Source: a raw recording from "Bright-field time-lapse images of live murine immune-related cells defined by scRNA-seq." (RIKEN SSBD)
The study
The depositors filmed single live mouse cells in bright field, then isolated each with an automated cell picker and profiled it by single-cell RNA sequencing, which gave its type. One set covers three cell lines; the other, which includes this movie, covers primary peripheral blood mononuclear cells (CD4+ T, CD8+ T and B cells).

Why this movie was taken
It is one recording of many in a collection pairing live images with sequencing-defined cell types; it was not chosen for any event. It shows one primary CD8+ T cell. Greyscale transmitted light, Nikon Ti2-E, 20x objective, one focal plane; there is no fluorescent marker, and brightness is optical contrast that depends on focus. 30 frames, 1 min apart, 0 to 29 min. The field is a 32 x 32 µm crop, enlarged 4x (0.08 µm per pixel as shown; original 0.32 µm), with fixed contrast and no frames dropped or averaged. The crop appears re-centred on the cell in each frame (inferred), so travel across the dish cannot be read. Any other cell in view is of unknown type. No treatment or stimulus is recorded; medium, temperature and substrate are unknown.

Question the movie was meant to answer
What do the shape, outline and internal texture of this cell look like over 29 min, and do they change?

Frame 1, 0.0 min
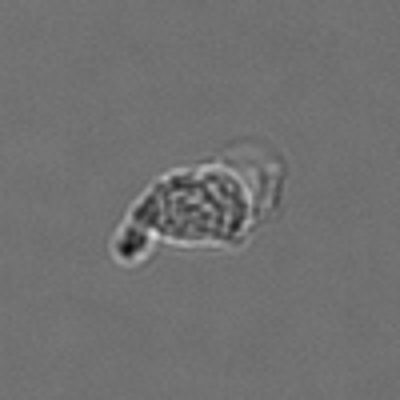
This CD8+ T cell is already polarised, with a thin sheet at one end and a narrow knob at the other, the shape T cells take when they crawl. A resting blood lymphocyte is usually a small sphere, mostly nucleus with a thin rim of cytoplasm. In migrating T cells generally, Rac-driven actin polymerisation pushes out a flat front, Rho and myosin II drive contraction and rear detachment, and the rear forms a uropod, with the centrosome and most microtubules behind the nucleus (PMC2808253). This layout lets the cell crawl and scan other cells for antigen.

Here the faint, organelle-poor veil extends about 3 µm beyond the body and is probably a lamellipodium. The body, about 9 by 6 µm, must hold most of the nucleus, although its mottled texture mixes chromatin, organelles and surface folds, and no nuclear border is clear. The dense knob, about 2 µm across and joined by a slight neck, is probably the uropod, which in other T cells is 3 to 5 µm long and up to 3 µm wide (PMC2276041). The outline runs continuously into it, which argues against an attached fragment; a bleb is less likely because the knob is dense rather than clear.

The recording asks whether this front-rear arrangement lasts, turns or collapses over 29 min. Re-centring hides travel, so a single frame cannot show that the cell is moving, nor what polarised it, since no stimulus is recorded.

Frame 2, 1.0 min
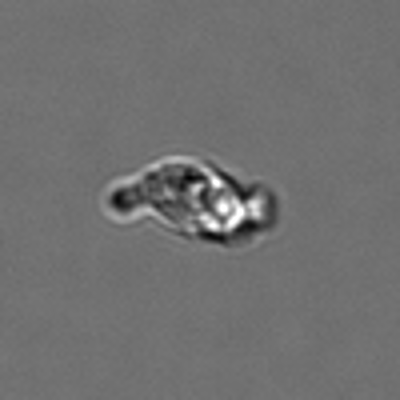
The CD8+ T cell keeps its front-rear polarity but has rebuilt its front within a minute. The broad, thin veil is gone. In its place is a compact lobe about 3 µm across, set off by a notch, with only a faint fringe along one side. The sheet probably lost adhesion and was drawn in as its actin network disassembled or contracted, while a thicker protrusion formed. Actin turns over in seconds, so one minute is long enough, but the order of steps falls between frames.

The front half now has strong bright and dark contrast, while the rear keeps its earlier look. That argues against a whole-field focus change and suggests the front has thickened or lifted off the substrate. The bright patches are therefore probably lensing, not new organelles.

The dense knob persists and joins the body more smoothly, supporting a uropod. The knob-to-front axis has swung by roughly 30°, which fits a turn, though passive pivoting is possible.

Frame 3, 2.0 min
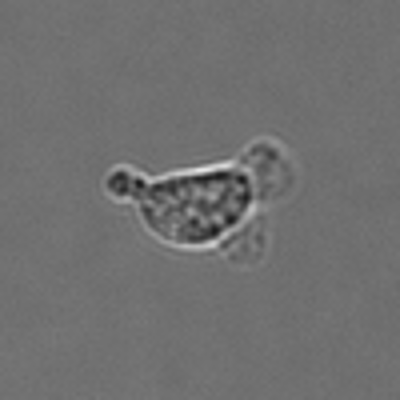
The CD8+ T cell has spread its front again, now as two thin lobes instead of one compact protrusion. The larger reaches about 3 to 4 µm from one corner of the leading side and the smaller about 3 µm beside it, with almost no veil between them. Both are faint and lack the body's dense granules, so they are probably thin, actin-driven lamellipodia. Their margins are smooth and nearly circular, however, so flattened blebs remain possible. In other crawling leukocytes such protrusions increase when the cell changes direction (PMC5614560), and competing fronts end with one retracting (PMC10150694), but a single sheet partly hidden under the body could look similar.

The strong lensing has gone and the body shows even mottling, supporting the idea that the front had briefly thickened or lifted and has now flattened. The uropod persists with a narrower neck, probably squeezed by actomyosin. The straight body edge running from it to the larger lobe suggests a cortex under tension. Polarity has therefore survived a rapid front rebuild.

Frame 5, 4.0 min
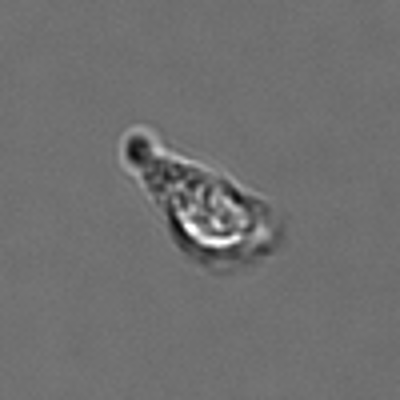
The CD8+ T cell briefly pulls itself in, then elongates again along a turned axis, so its polarity is labile but recoverable. By 3 min it is a compact body about 7 µm across with no projecting knob, only a blunt corner on the old rear side and one broad veil opposite. Myosin-driven contraction and weakened adhesion probably shortened it; the uropod may have been drawn in or tilted out of sight above or below the body. A minute later the cell is about 15 µm long, and the knob is back at the end of a tapering rear. That return supports an integral uropod rather than debris.

The knob-to-body axis has swung by roughly 30° and the new front lies toward the former smaller lobe, which fits a turn, though pivoting remains possible. The strong lensing crescent returns only around the front half, so this region has probably thickened or lifted again; the nuclear bulk may contribute.

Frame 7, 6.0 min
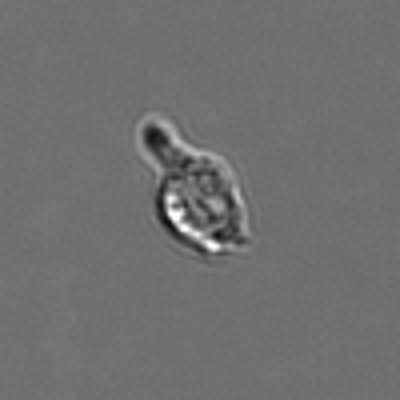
The CD8+ T cell spreads its front and then gathers it in, while keeping its uropod at the same end. At 5 min the leading side is broad and flat, with a faint veil reaching about 3 µm from one corner, probably a lamellipodium. By 6 min this sheet has gone, leaving a small pointed tip, and the cell has shortened from about 14.5 to 13 µm.

The granular, tapering rear has also emptied into a rounded body, so the uropod now stands out as a stalk about 4 µm long. Actomyosin contraction probably squeezed cytoplasm, and perhaps the nucleus, forward; pull from a still-attached uropod tip could also stretch the stalk. Because each frame is re-centred, whether the rear stayed put on the dish while the front came back cannot be read.

The strong lensing faded during spreading and returned with compaction, supporting a thickness change. Because it now runs along one flank almost to the neck, my earlier placing of it in the front was too narrow: it more likely marks the thick, rounded body. The axis shifts by only about 5°, so polarity has held.

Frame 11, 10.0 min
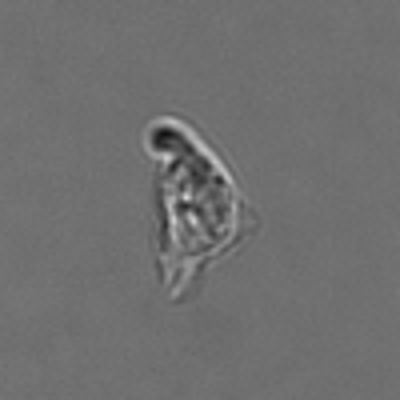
The CD8+ T cell turns by trying several protrusions and keeping only some, while its rear persists. At 7 min the flattened body extends a thick, dense lobe on one flank and a faint, ruffled veil at the adjacent edge. Both are gone by 8 min, when the body compacts and strong lensing spreads across it. By 9 min the cell has stretched to about 15 µm behind a narrow tip on the former veil side. This supports competition between front lobes. In other leukocytes such competition is probably settled mechanically, as stretching weakens each front (PMC10150694), though here a new tip could also have arisen independently.

Now that tip is forked and about 4 µm long, with a second faint veil on the flank, so the front is splitting again. The knob-to-tip axis has swung roughly 30° since 6 min, but the knob-to-body axis only about 10°. The knob persists, but its stalk has shortened and the rear is hooked; this bending makes rigid passive pivoting less likely. Probably the front steers while actomyosin holds the uropod together and the rear realigns later.

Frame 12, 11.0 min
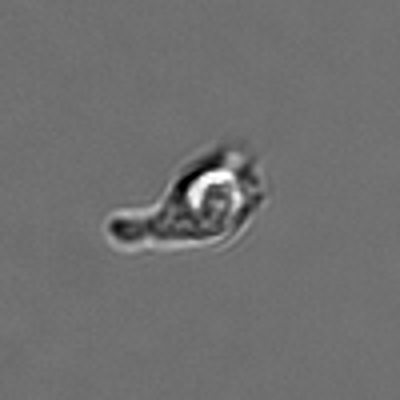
The CD8+ T cell has reorganised around a sharply different axis: its knob-to-body axis swings by roughly 80° in one minute, toward the flank that carried the faint second veil. The forked tip has gone, so the flank protrusion probably won the competition as the fork lost adhesion and its actin disassembled. A fresh lobe arising between frames could look the same.

A stalk and knob about 4 µm long now lie nearly in line with the body. If this is the old uropod, the hooked rear has straightened, supporting my suggestion that the front steers and the rear follows, although swivelling around an attached uropod could contribute. Its identity is not secure, however. Relative to the cell centre the new knob lies about 85° from the old knob but only about 55° from the collapsed fork, so the fork could instead have contracted into a new rear while the old uropod was absorbed. One-minute sampling cannot separate these.

The cell has also compacted, with strong lensing back around its front half, again suggesting a thick or raised region, perhaps shaped by the nucleus. Beyond it, small bumps replace any broad sheet; they are probably ruffles or short blebs. The cell is therefore still polarised after the turn, but persistence of the same uropod is an inference.

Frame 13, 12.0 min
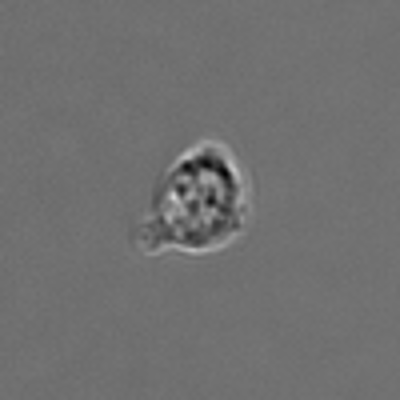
The CD8+ T cell has drawn in its rear and rounded up, keeping only a weak sign of its polarity. It shortens from about 13 to 10 µm as the tapering rear fills out into a body roughly 9 by 7 µm. The uropod shrinks to a pale bud about 2.5 µm long, on the same side as before. Actomyosin contraction probably pushed its cytoplasm and organelles into the body, perhaps as its tip lost adhesion; tilting out of focus could also weaken its contrast.

The front bumps have mostly gone, leaving a smooth edge and a blunt peak on a neighbouring flank, so the direction chosen at 11 min is not yet a settled front. Whether the peak is a new protrusion is unclear.

The strong lensing gives way to coarse mottling although the cell shortened, so lensing does not simply track compaction, as I had implied; local height, tilt or nuclear position probably matter too.

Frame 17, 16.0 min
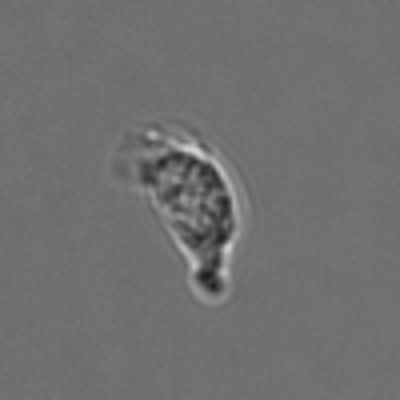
The CD8+ T cell rebuilds a clear front-rear axis and turns again, this time leaving its losing protrusion briefly visible. At 13 min the pale bud is once more a dense knob, behind a lobed, strongly lensing front. The weak polarity at 12 min was therefore transient, with the uropod either refilled or tilted back into focus.

By 14 min the cell has stretched to about 18 µm, its longest so far, behind a thin leading tip. At 15 min it is shorter and a broad rim caps the body, while a small crumpled projection sits on the flank that faced the old tip. This is probably the old front losing adhesion and being withdrawn. It is gone by 16 min, when a faint veil, probably a lamellipodium, reaches about 3 µm from the opposite side of the front. This sequence strengthens the case for competing protrusions.

The axis swings roughly 60° from 14 to 16 min while the necked uropod stays dense, fitting front-led steering with a contractile rear; some pivoting remains possible.

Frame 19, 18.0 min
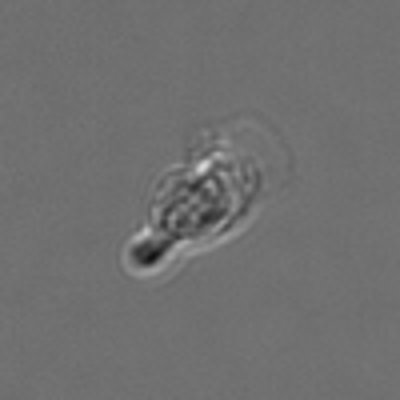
The CD8+ T cell abandons one front and spreads a larger one on the opposite flank, swinging its axis by about 60° in two minutes. At 17 min the faint veil from 16 min is gone. A granular, crumpled projection about 3 µm long sits at the leading end, probably a collapsing front or ruffle, and the uropod is drawn close against the body. By 18 min only a faint trace of that projection remains. Beside it a broad, smooth veil reaches about 4 µm past the body, probably a lamellipodium, so the 16 min veil did not set a lasting direction.

The uropod is again a dense stalk about 4 µm long, opposite the new veil, supporting a rear that realigns as the front changes.

The body now looks thinner at its margins, around a rounded, mottled core about 5 µm wide. This is probably the nucleus, better outlined as the surrounding cytoplasm flattens, though overlapping folds or focus could mimic its border.

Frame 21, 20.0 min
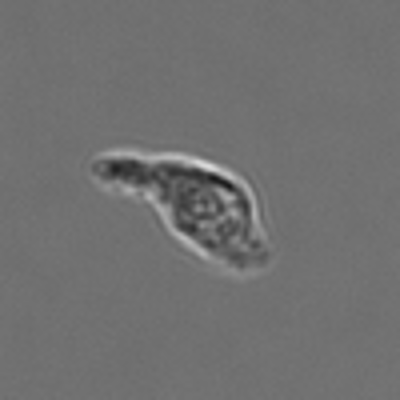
The CD8+ T cell loses its broad front and elongates behind a narrower one, swinging its knob-to-body axis by roughly 65° over two minutes. By 19 min almost all of the veil is gone, with only a slight fringe left, while a dense wedge projects from the flank beside it. By 20 min this wedge has become a blunt, granular front and the cell has stretched to about 16 µm. The veil probably lost adhesion as its actin disassembled while the flank protrusion took over; so even the large 18 min sheet did not fix a lasting direction.

The uropod first stays a dense knob with a sharp neck, then becomes a longer, granular tail that merges smoothly with the body. Forward pull against an attached rear probably stretched it and opened the neck, though cytoplasm flowing backward could also contribute. The tail lies about 30° off the body axis, favouring front-led bending over rigid pivoting.

The rounded core no longer has a clear edge, leaving its identity as the nucleus unconfirmed.

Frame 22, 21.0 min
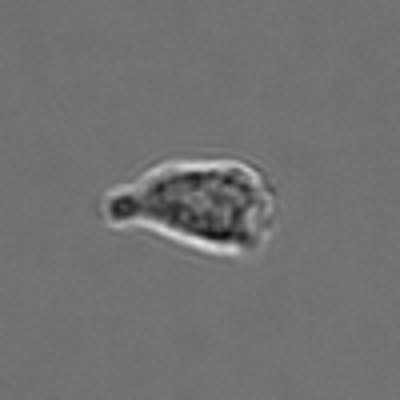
The CD8+ T cell pulls its stretched rear back in and realigns it behind a broader front, completing an extend-then-contract step. It shortens from about 16 to 14 µm as the long granular tail becomes a dense knob about 2 µm across on a short neck, while the body widens to about 7 µm. Actomyosin contraction probably drove tail cytoplasm and organelles into the body, perhaps as the rear lost adhesion. Recoil of a stretched tail would look similar.

The tail's bend is gone and the knob now lies nearly in line with the body, after the knob-to-body axis swings about 25°. This again fits a rear that realigns after the front turns.

The blunt, granular front has become a wide face edged by a faint, scalloped fringe about 1 µm deep, probably ruffles or a new lamellipodium. Its dark corner may be the remnant of the 20 min front. The body's flanks now carry a continuous bright rim, more than twice as strong as at 19 min. The body has probably become taller and steeper-sided, or lifted, although a small focus change would do the same. The mottling still shows no nuclear border.

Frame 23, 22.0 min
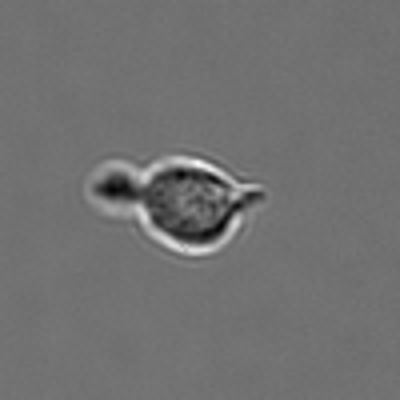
The CD8+ T cell gathers in its broad front and rounds its body, yet stays polarised. The wide, scalloped face seen at 21 min has gone, leaving a pointed projection about 2 µm long. This is probably the last attached piece of a withdrawing front, its actin sheet dismantled around it; a new narrow protrusion could look the same. Because overall length stays near 14 µm, this is local rounding rather than whole-cell shortening. Cortical tension, no longer opposed by a spread front, probably shaped the smooth, finely mottled oval, which may be largely filled by nucleus, though no nuclear border is clear.

The uropod now extends about 3 to 4 µm from a sharp neck and is dense, with a broad halo. The body margin, too, is now ringed by a thick bright rim, about two to three times stronger than in the first 20 min. The change therefore involves the whole cell: it has probably become taller and less spread, or moved relative to the focal plane. The uropod may be tilted as well, but its halo alone does not show that it has lifted off separately, and it makes a true gain in uropod volume hard to judge.

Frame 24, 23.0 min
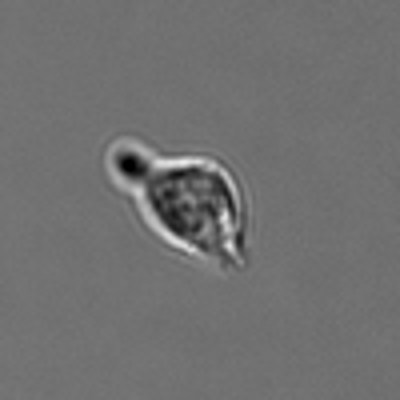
The CD8+ T cell rebuilds its front around the end that had narrowed to a point, and turns slightly as it does so. The body now flares from the neck and tapers into a ridged, forked wedge, with a bright streak running about 3 to 4 µm back from its tip and a faint fringe beside it. The streak is probably a fold or ridge in a thin, actin-rich front. Because the new front arises at the same end as the 22 min projection, that projection may have seeded regrowth, so I favoured a withdrawing remnant too strongly.

Overall length stays near 14 µm while the knob-to-body axis swings roughly 20°, fitting modest steering, though pivoting is possible. The uropod shortens from a streak into a rounder, darker knob about 2 µm across, probably by cortical contraction. The strong bright rim still surrounds both knob and body, so the knob's darkness may reflect height or focus rather than denser contents.

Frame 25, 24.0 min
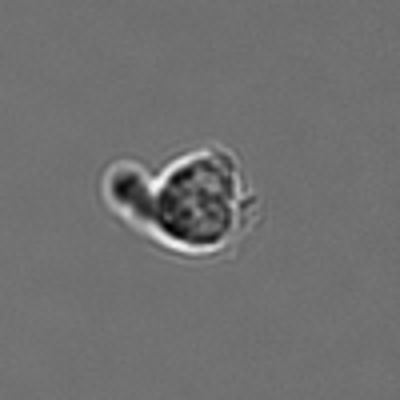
The CD8+ T cell replaces its forked wedge with a broader front and turns again, its rear lagging behind. It shortens from about 14 to 12.5 µm as the tapered body becomes a rounded one about 6 to 7 µm across, probably as cortical contraction drew the wedge in. A faint, pleated fringe now reaches about 2 µm beyond a wide leading face, with one short dark spike in it. This is probably a thin, ruffling lamellipodium with actin-rich folds, though withdrawing remnants of the wedge could look similar.

The front swings back by about 25 to 35° as seen from the knob, reversing the 23 min turn, and the body centre by about 20°. Yet the uropod stalk still points roughly along the 23 min axis and meets the body at an angle. This bend again favours front-led steering over rigid pivoting.

The uropod has lengthened to about 4 µm and grades into a paler base where it joins the body, probably a stretched neck. Its halo is as broad as before, matching the strong rim round the body, so it gives no separate evidence of lifting. The body's coarse mottling still shows no nuclear border.

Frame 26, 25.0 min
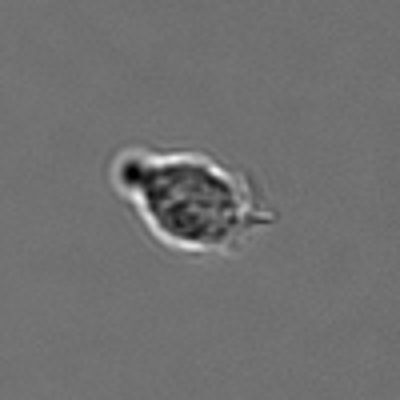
The CD8+ T cell pulls its uropod stalk into the body and brings its rear back into line, while one spike at the front lengthens. The stalk, about 4 µm long at 24 min, has become a dark knob about 2 µm across on a tapered body corner. Cortical contraction probably moved stalk contents forward, as at 21 min. Halo and focus affect its contrast, so its darkness is not evidence of denser contents.

The knob-to-body axis swings only about 10 to 15°, yet the stalk's bend is gone, again fitting a rear that realigns after the front turns.

The front spike has grown from about 1 to over 2 µm, with faint, uneven fringe on either side. Its persistence at the same part of the front favours a lasting actin-rich fold or microspike over a brief ruffle. A tether left as the sheet around it withdraws could look the same, so whether it is advancing or being left behind is open.

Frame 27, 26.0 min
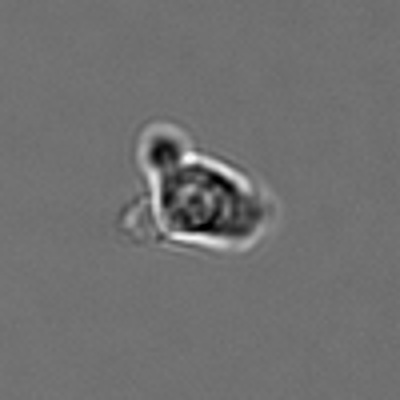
The CD8+ T cell withdraws its front spike and opens a second protrusive site beside its rear, so protrusion is no longer confined to the end opposite the uropod. The spike and uneven fringe have given way to a blunt end with a smooth, faint rim about 1 µm deep. The spike's loss within a minute weakens my suggestion of a lasting structure.

A thin, crumpled veil now reaches about 3 µm from the flank next to the uropod, where the edge was smooth. It is probably a new, ruffling lamellipodium, formed as local Rac activity overcame rear-type contractility there. A blistered membrane or withdrawing sheet could look similar.

The uropod has become a necked knob about 2 to 2.5 µm across, and the knob-to-body axis swings roughly 25°. The knob now sits at an angle to the long body, favouring bending over rigid pivoting.

The body has stronger contrast around a ring about 3.5 µm across, smaller than expected for a whole nucleus; lensing through a thicker body is likelier, in keeping with the strong bright rim around most of its margin.

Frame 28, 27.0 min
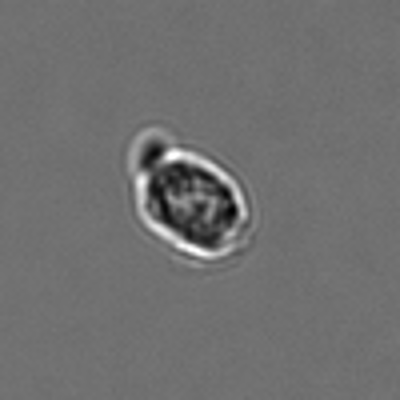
The CD8+ T cell withdraws its protrusions and rounds into a compact oval, but keeps its uropod. The crumpled veil beside the rear is gone, leaving a smooth flank, so that second protrusive site did not capture the front. Its actin was probably dismantled as cortical tension returned, though the veil could have folded under the body. The blunt front has also been drawn in, leaving only a notch and a fringe about 1 µm deep opposite the uropod, perhaps a withdrawing remnant or a new ruffle.

The uropod is pressed close against the body as a flattened cap, its neck nearly lost, probably through cortical contraction. The knob-to-body axis barely changes, while the body's long axis swings roughly 30° into line with it. Here alignment came from reshaping the body rather than from the rear following the front, so my front-led account does not cover every step.

The central ring has dissolved into coarse mottling, supporting lensing over a nuclear border.

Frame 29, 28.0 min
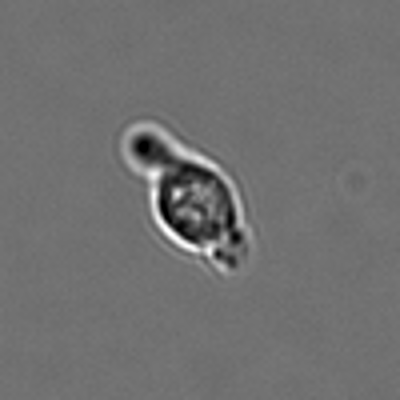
The CD8+ T cell re-extends at both ends along the axis it held a minute ago, regaining its elongated crawling shape without turning. Overall length rises from about 11.5 to 13 µm, while the knob-to-body axis shifts by only about 5°.

A crumpled front now reaches about 2 to 2.5 µm beyond the body, exactly where the notch and fringe lay at 27 min, so that fringe was more likely an early ruffle than a withdrawing remnant. Two dense, ridged arms flank a paler gap, probably folded, actin-rich membrane; clustered small blebs could look similar.

The flattened rear cap has drawn out into a stalk about 3.5 µm long with a dark, round tip. Pull from the new front against an attached uropod could stretch it, and contraction could also push cytoplasm into it; the narrower body fits a transfer of volume to both ends, but one focal plane cannot show volume. A strong bright rim surrounds body and stalk alike, so the whole cell probably still stands tall or out of focus. Brighter patches within the body are probably lensing, and no nuclear border is clear.

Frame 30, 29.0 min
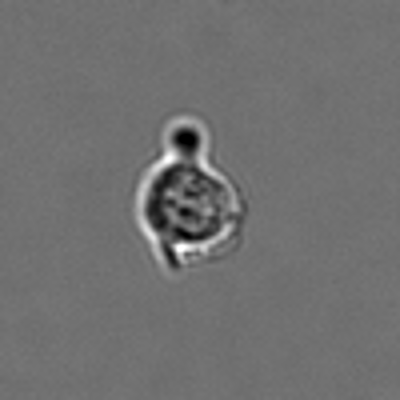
The CD8+ T cell ends the recording by swapping its crumpled front for a thin sheet and drawing in its rear, shortening from about 13 to 11.5 µm. The two dense arms give way to a faint veil, nearly 2 µm deep, around much of the side opposite the uropod, edged by a straight spike about 2 µm long. This is probably a lamellipodium unfolding from the ruffle, with an actin-rich fold at its margin; a separate new sheet could look the same.

The stalk contracts into a dark, necked knob about 2 µm across, probably by actomyosin squeezing, and the body fills out to about 7 by 6 µm. The knob-to-body axis swings roughly 40°, while the front shifts much less. The rear was already aligned, so this is not rear lag: either the uropod swung, perhaps because it was loosely anchored, or the body rotated.

Over 29 min, then, the front is rebuilt almost every minute, whereas a uropod-like knob stretches, shrinks and returns. Polarity is durable but its direction is not; travel and nuclear position remain unresolved.

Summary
This CD8+ T cell stays polarised for most of the 29 min but keeps changing direction. In migrating T cells generally, Rac-driven actin pushes out the front, while Rho and myosin II drive contraction and rear detachment behind a uropod (PMC2808253); nothing here labels these molecules, so applying that scheme is inference. The cell starts with a thin veil opposite a dense knob (0 min). It then rebuilds its front almost every minute as sheets, forked tips, wedges or ruffles. Competing protrusions appear at 2, 7, 10 and 15 min, and large axis swings follow at 11, 16, 18 and 19 to 20 min. The net turn is not steady: about 100° one way by 9 min, about 175° back by 16 min, then about 190° the first way by the end. The rear often bends or lags, then realigns (20 to 21, 24 to 25 min, probably 10 to 11), which suggests front-led steering. Not every step fits: at 27 min the body reshapes instead, and at 29 min the knob swings more than the front. Length varies between about 10 µm (12 min) and 18 µm (14 min), probably through protrusion and actomyosin contraction. The uropod disappears from view at 3 min and weakens at 12 min, and a knob returns both times. From 20 min the whole cell margin gains a strong bright rim, so the body has probably become taller and less spread, or focus has shifted.

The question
Shape and outline change strongly, and the movie shows this clearly: a veiled crawler at 0 min, a hooked body with a forked tip at 10 min, a long bent cell at 20 min, a rounded body with a stalk at 24 min, and an oval with a necked knob at 29 min. The lasting feature is a knob, about 2 µm across, at one end. Internal texture is answered only partly. It alternates between mottling and strong lensing until about 13 min, and the outline is strongly rimmed from 20 min, but height, tilt and focus affect contrast, so organelle movement cannot be separated from optics. The nucleus is never securely outlined; candidate borders at 18 and 26 min did not last. Travel is unreadable because the crop follows the cell. Overall, the question is partly answered.

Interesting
1. A rear knob outlasts almost every front and returns after 3 and 12 min. The uropod may carry polarity memory, perhaps through stable myosin or ERM proteins. Its identity is least secure at 10 to 11 min, when the new knob lies nearer the collapsed fork than the old knob. Confidence is moderate for persistence and low for mechanism. Test with live myosin, ezrin and actin reporters at intervals of seconds, with and without ROCK inhibition.

2. From 20 min the body's bright rim more than doubles and stays strong, reaching the level seen in a round CD8+ cell from the same plate. The cell may have lost part of its adhesion while staying polarised; naive T cells on ICAM-1 alternate between adherent and non-adherent states (PMC10562802). A focus drift is the main alternative, and separate lifting of the uropod is not shown. Confidence is high for the optical change and low for its cause. Test with z-stacks and interference reflection microscopy.

3. The cell is polarised from the first frame with no recorded stimulus, and at 26 min briefly protrudes beside its rear. Of three other CD8+ cells viewed, one crawls with a similar knob and ruffling front, one stays round, and one is round apart from brief early and later protrusions, so this behaviour is not unique but not universal. It could reflect a primed or memory state, or handling or substrate; T cells polarise spontaneously on ICAM-1 (PMC2808253). Confidence is low from so few cells. Compare RNA profile and motility across CD8+ cells, substrates and chemokine levels.

